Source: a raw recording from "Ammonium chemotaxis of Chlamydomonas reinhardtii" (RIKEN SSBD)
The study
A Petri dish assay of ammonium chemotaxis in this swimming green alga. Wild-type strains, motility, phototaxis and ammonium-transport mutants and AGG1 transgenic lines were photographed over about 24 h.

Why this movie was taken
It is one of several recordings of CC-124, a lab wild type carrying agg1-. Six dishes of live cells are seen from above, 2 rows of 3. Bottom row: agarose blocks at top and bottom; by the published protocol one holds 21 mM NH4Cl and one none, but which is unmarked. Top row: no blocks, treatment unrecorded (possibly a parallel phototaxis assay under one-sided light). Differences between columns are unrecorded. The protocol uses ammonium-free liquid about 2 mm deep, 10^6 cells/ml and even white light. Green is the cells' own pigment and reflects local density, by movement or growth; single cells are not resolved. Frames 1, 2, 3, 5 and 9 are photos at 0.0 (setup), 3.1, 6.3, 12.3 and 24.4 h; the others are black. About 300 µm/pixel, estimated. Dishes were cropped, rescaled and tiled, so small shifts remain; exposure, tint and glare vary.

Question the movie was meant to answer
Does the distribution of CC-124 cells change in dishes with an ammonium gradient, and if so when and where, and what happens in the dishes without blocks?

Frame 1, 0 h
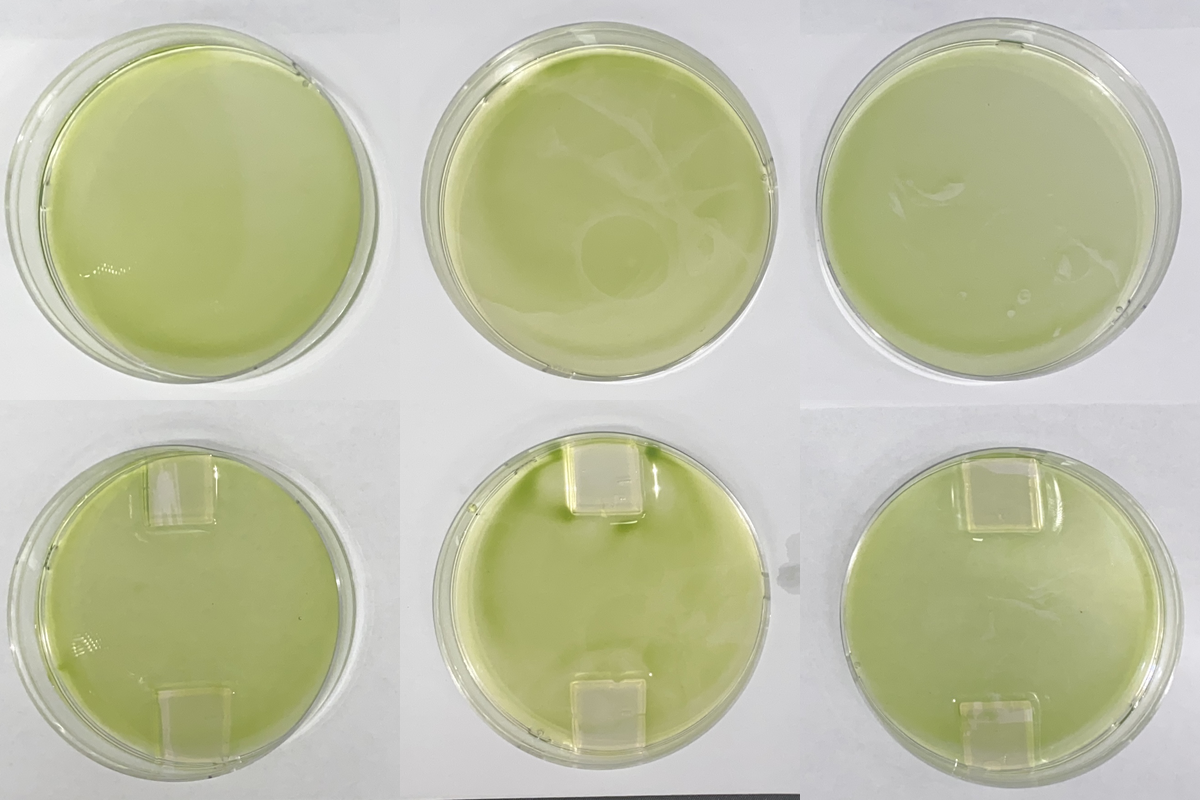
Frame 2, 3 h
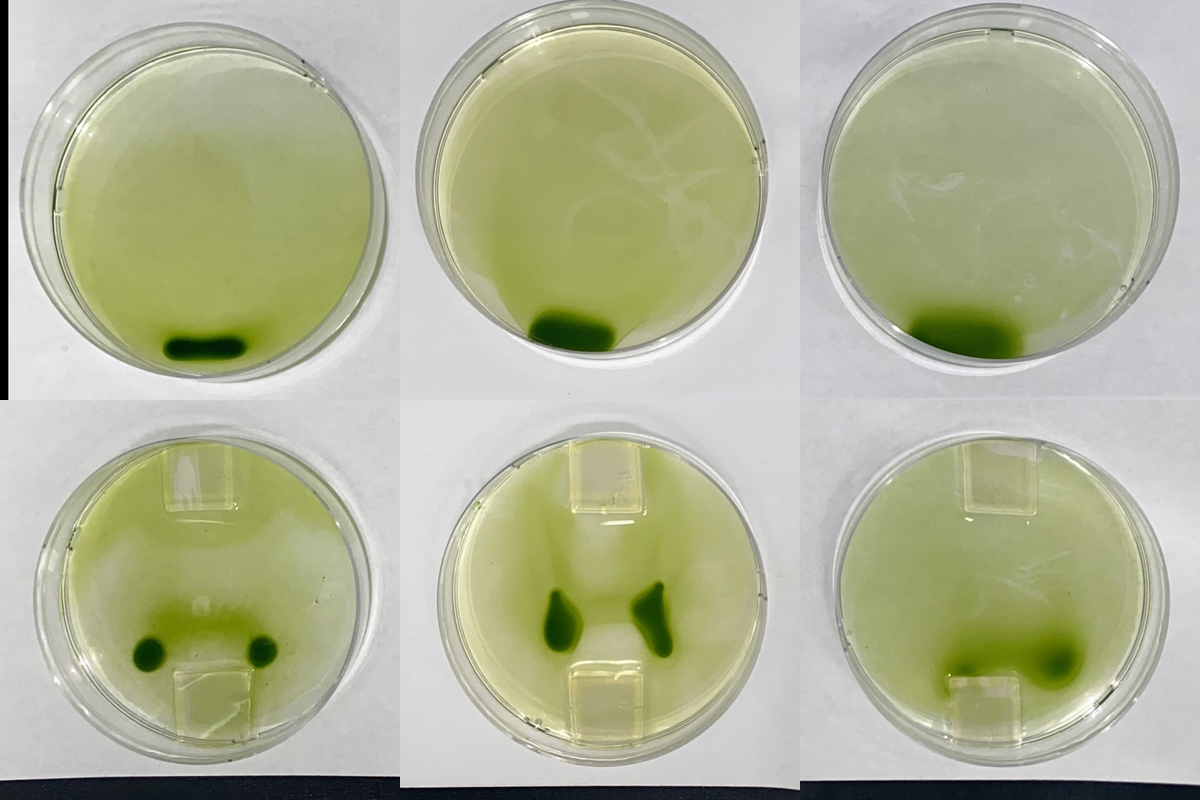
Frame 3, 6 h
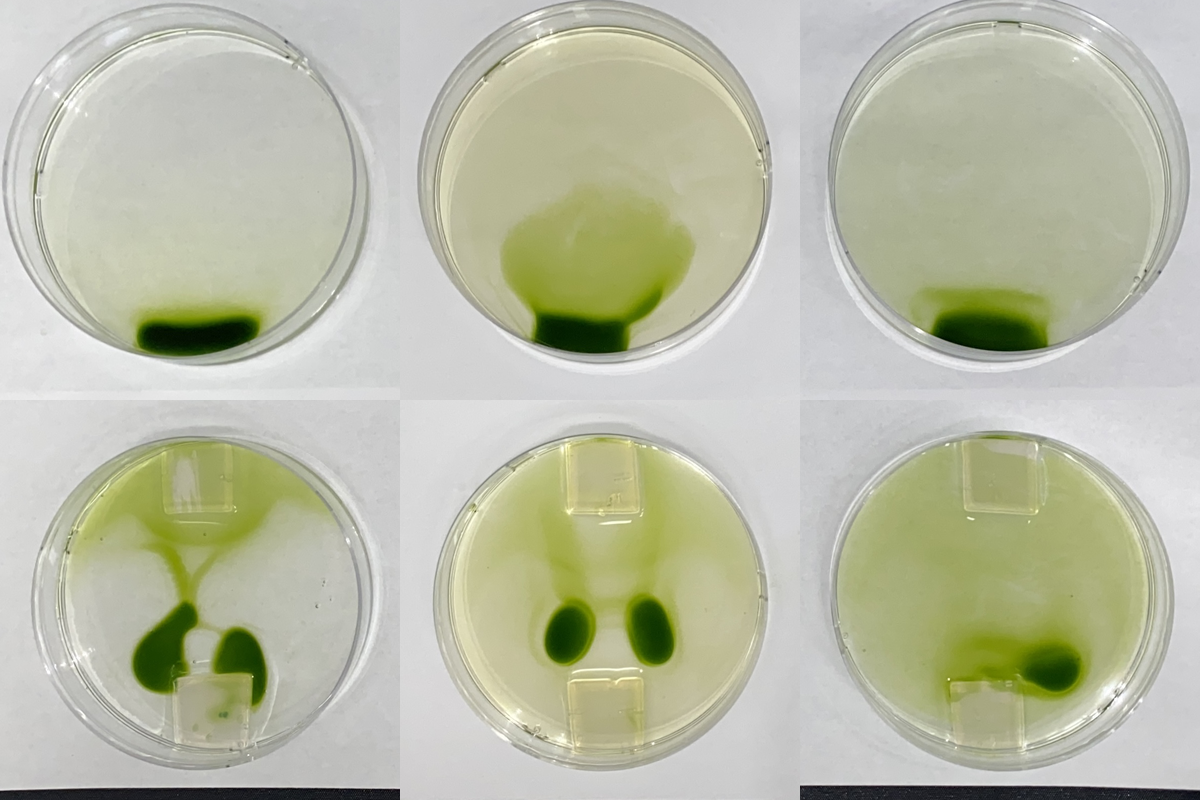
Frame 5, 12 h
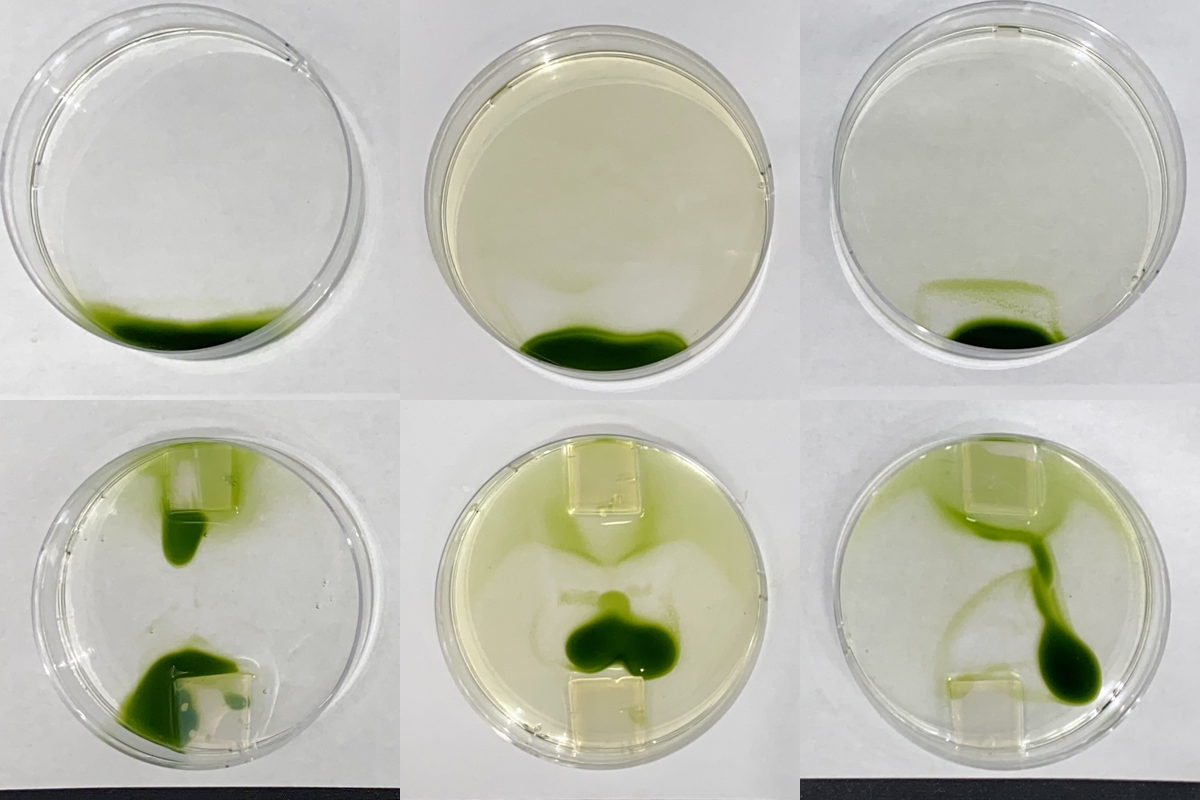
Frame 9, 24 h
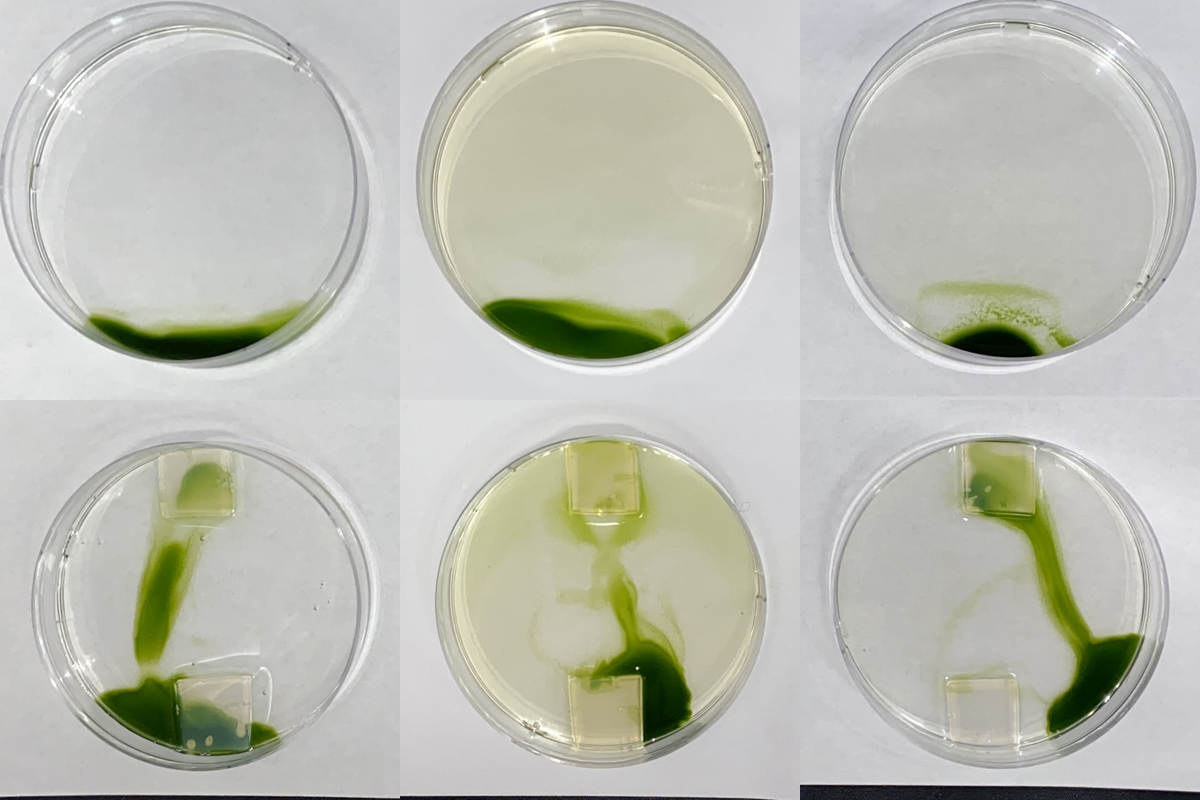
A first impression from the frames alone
Departed masses leave outlines rather than filled footprints. Seen: where dense masses or fronts stood earlier, lasting traces appear as rims. The right no-block dish keeps a rounded rectangular rim from 6 to 24 h. The middle block dish keeps a curved outline beside the former left mass and a straight bar where the bridge between the masses ran, at 12 and 24 h. The right block dish keeps a thin arc in nearly the same place at 12 and 24 h. Established: Chlamydomonas flagella stick to surfaces in a blue-light-dependent way. Inference: dense masses may shade their own interior so that only lit cells at the edge stick, making each trace a record of a past lit boundary. The earlier notes mention stuck cells but not why edges are favoured. Edge-focused sedimentation or recirculating flow could also produce rims.

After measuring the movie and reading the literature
Moving algal masses leave lasting faint lines
In 7 of 15 dishes of swimming algae, faint green lines stayed almost fixed for hours after the cells had moved on, some of them near earlier borders of green patches; whether the cells are stuck there, and why borders are favoured, cannot be told from these photos.

No test of attachment, dwell time or light dependence can be run on these photos, so the cause is open. What can be said is that lasting green lines remain after CC-124 masses move: 7 of 15 dishes in 3 movies, 3 of 6 in this one.

In the right dish without blocks, a rounded rectangular rim stands ahead of the wall mass; in the middle block dish, a bar and a weak arc remain where a pair of masses and their bridge stood; in the right block dish, a thin arc persists. After registration they hold position within 1-5 pixels from 12 to 24 h, and the side rim and left arc already stand there at 6 h. The bar (0.170, then 0.124) is far above blank values (maximum 0.005), but the middle dish's left arc (0.026) barely passes its own 12 h blank maximum (0.024). Vacated ground in the no-block dish at 12 h is as clear as the open dish.

The title 'outlines, not footprints' is too strong. The rim lies 7-8 mm outside the dense mass, at the foot of its halo. The middle-dish bar is a filled band left by the bridge. The right-dish arc matches no earlier edge. By 24 h clumps occupy part of the cleared strip. Of the 7 dishes, 4 have a line tied to an earlier visible border, none to a dense edge.

In the other movies, lines appear in 4 of 9 dishes and mostly fade: a faint bar in the same no-block position, a V, two streaks and an arch. The bar-and-rim form is absent from all four left and middle no-block dishes. The 9_27 arch lies 0.5-2 mm from the border of a clearing in suspension little denser than at the start, so shading by a dense mass is not needed for it.

The likeliest account is that a few cells stick or settle where a border or narrow band stood, while swimmers leave. Blue light strengthens single-cell flagellar adhesion (PMC7759384), and the assay uses white light. Deposition by flow is the main rival. Edge sticking through self-shading is possible for the dense masses but gains no support: the rim follows no clearly constant level of the earlier density.

The nearest paper, PMC10319813, uses this assay and discusses adhesion as an aid to collective migration; I found no residual lines in the text read, and its figures could not be viewed. A rinse, a red-light repeat and frames minutes apart would decide.

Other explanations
(a) Self-shading, with light-gated sticking at the lit edge (first reader), about 13%. For: blue light raises adhesion force; rim level of the 6 h halo is even (red 157, sd 3.9, against about 20 for the curve shifted 8-15 px inward), but outward shifts are equally even (4.5-5.1) and the rim itself is already present at 6 h, so this is no real support; at 3 h the level is no more even on the rim (sd 10.8) than on shifted curves (7.0). Against: lines 3-8 mm outside dense edges, filled bridge band, the arch in dilute suspension (G/B 0.33-0.42 at 3 h against 0.23-0.29 at the start), late clumps inside. Light under a mass was not measured; a rule of density times light could still hold for dense masses.
(b) Recirculating flow or sinking gathers cells in lines at plume edges, about 23%; it can also feed the favoured account. For: paired plumes and arches beside blocks, and V and streaks that match no dense edge. Against: no flow measured; the no-block dish has a rim too.
(c) Freely swimming cells held at a standing light or chemical border, about 7%. The bar lies across the presumed light axis and could reflect the cover's edge. Against: it appears only in the right column; curved arcs outlive their masses. Swimming in the lines was not tested.
(d) Image artefact, about 2%. Each dish was cropped, rescaled and tiled, and the photos are 3-12 h apart. Cropping and rescaling shift positions by a few pixels but cannot draw green lines; no averaging or projection is involved. The sparse sampling can hide the parent border and can make separate lines look like one lasting line.

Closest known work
Nearest: PMC10319813 (opened): same assay, strain and masses; residual lines not reported in the parts read. What is left as new is only the description of lasting lines after masses move. PMC7759384 (opened at passages): single-cell flagellar adhesion stronger in blue than red light, citing Kreis et al. 2018 Nat Phys, which I did not open; no population pattern. PMC8633776 (opened at passages): dense Chlamydomonas aggregates in dim light through self-made oxygen gradients; red light used to avoid surface adhesion; pattern reversible, no lasting rims described in the passages. PMC11621555 (opened at passages): follow-up on ammonium chemotaxis; gliding and adhesion mentioned, no outlines. Abstract only: PMC11499643 (cyanobacteria gather at borders of lit regions; other organism, imposed light) and PMC4823988 (ring of Chlamydomonas below a bubble plume; flow driven, in suspension).

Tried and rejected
Dense-edge coincidence: rims miss the 3 and 6 h dense edges. Constant-density test of the lit-edge idea: gives no support. Shells at increasing distance from the former mass: informative only in the no-block dish; in the block dishes other structures intrude and no clear empty interior with a bright shell emerges. Peak finding at 6 h for both bars and the left arc, and at 25.2 h for the 9_24 bar, was captured by masses or the bridge and is not used. Blanks in the middle dish at 12 h reach 0.024, partly because the blank area crosses the faint cloud edge, so the left arc is not secure by amplitude alone. 9_24 dishes were not registered, so its bar was compared with earlier edges only roughly, and V and streaks were not matched to plume edges. The faint line in the 9_27 right dish was not measured or counted. Ten searches found no report of residual lines.

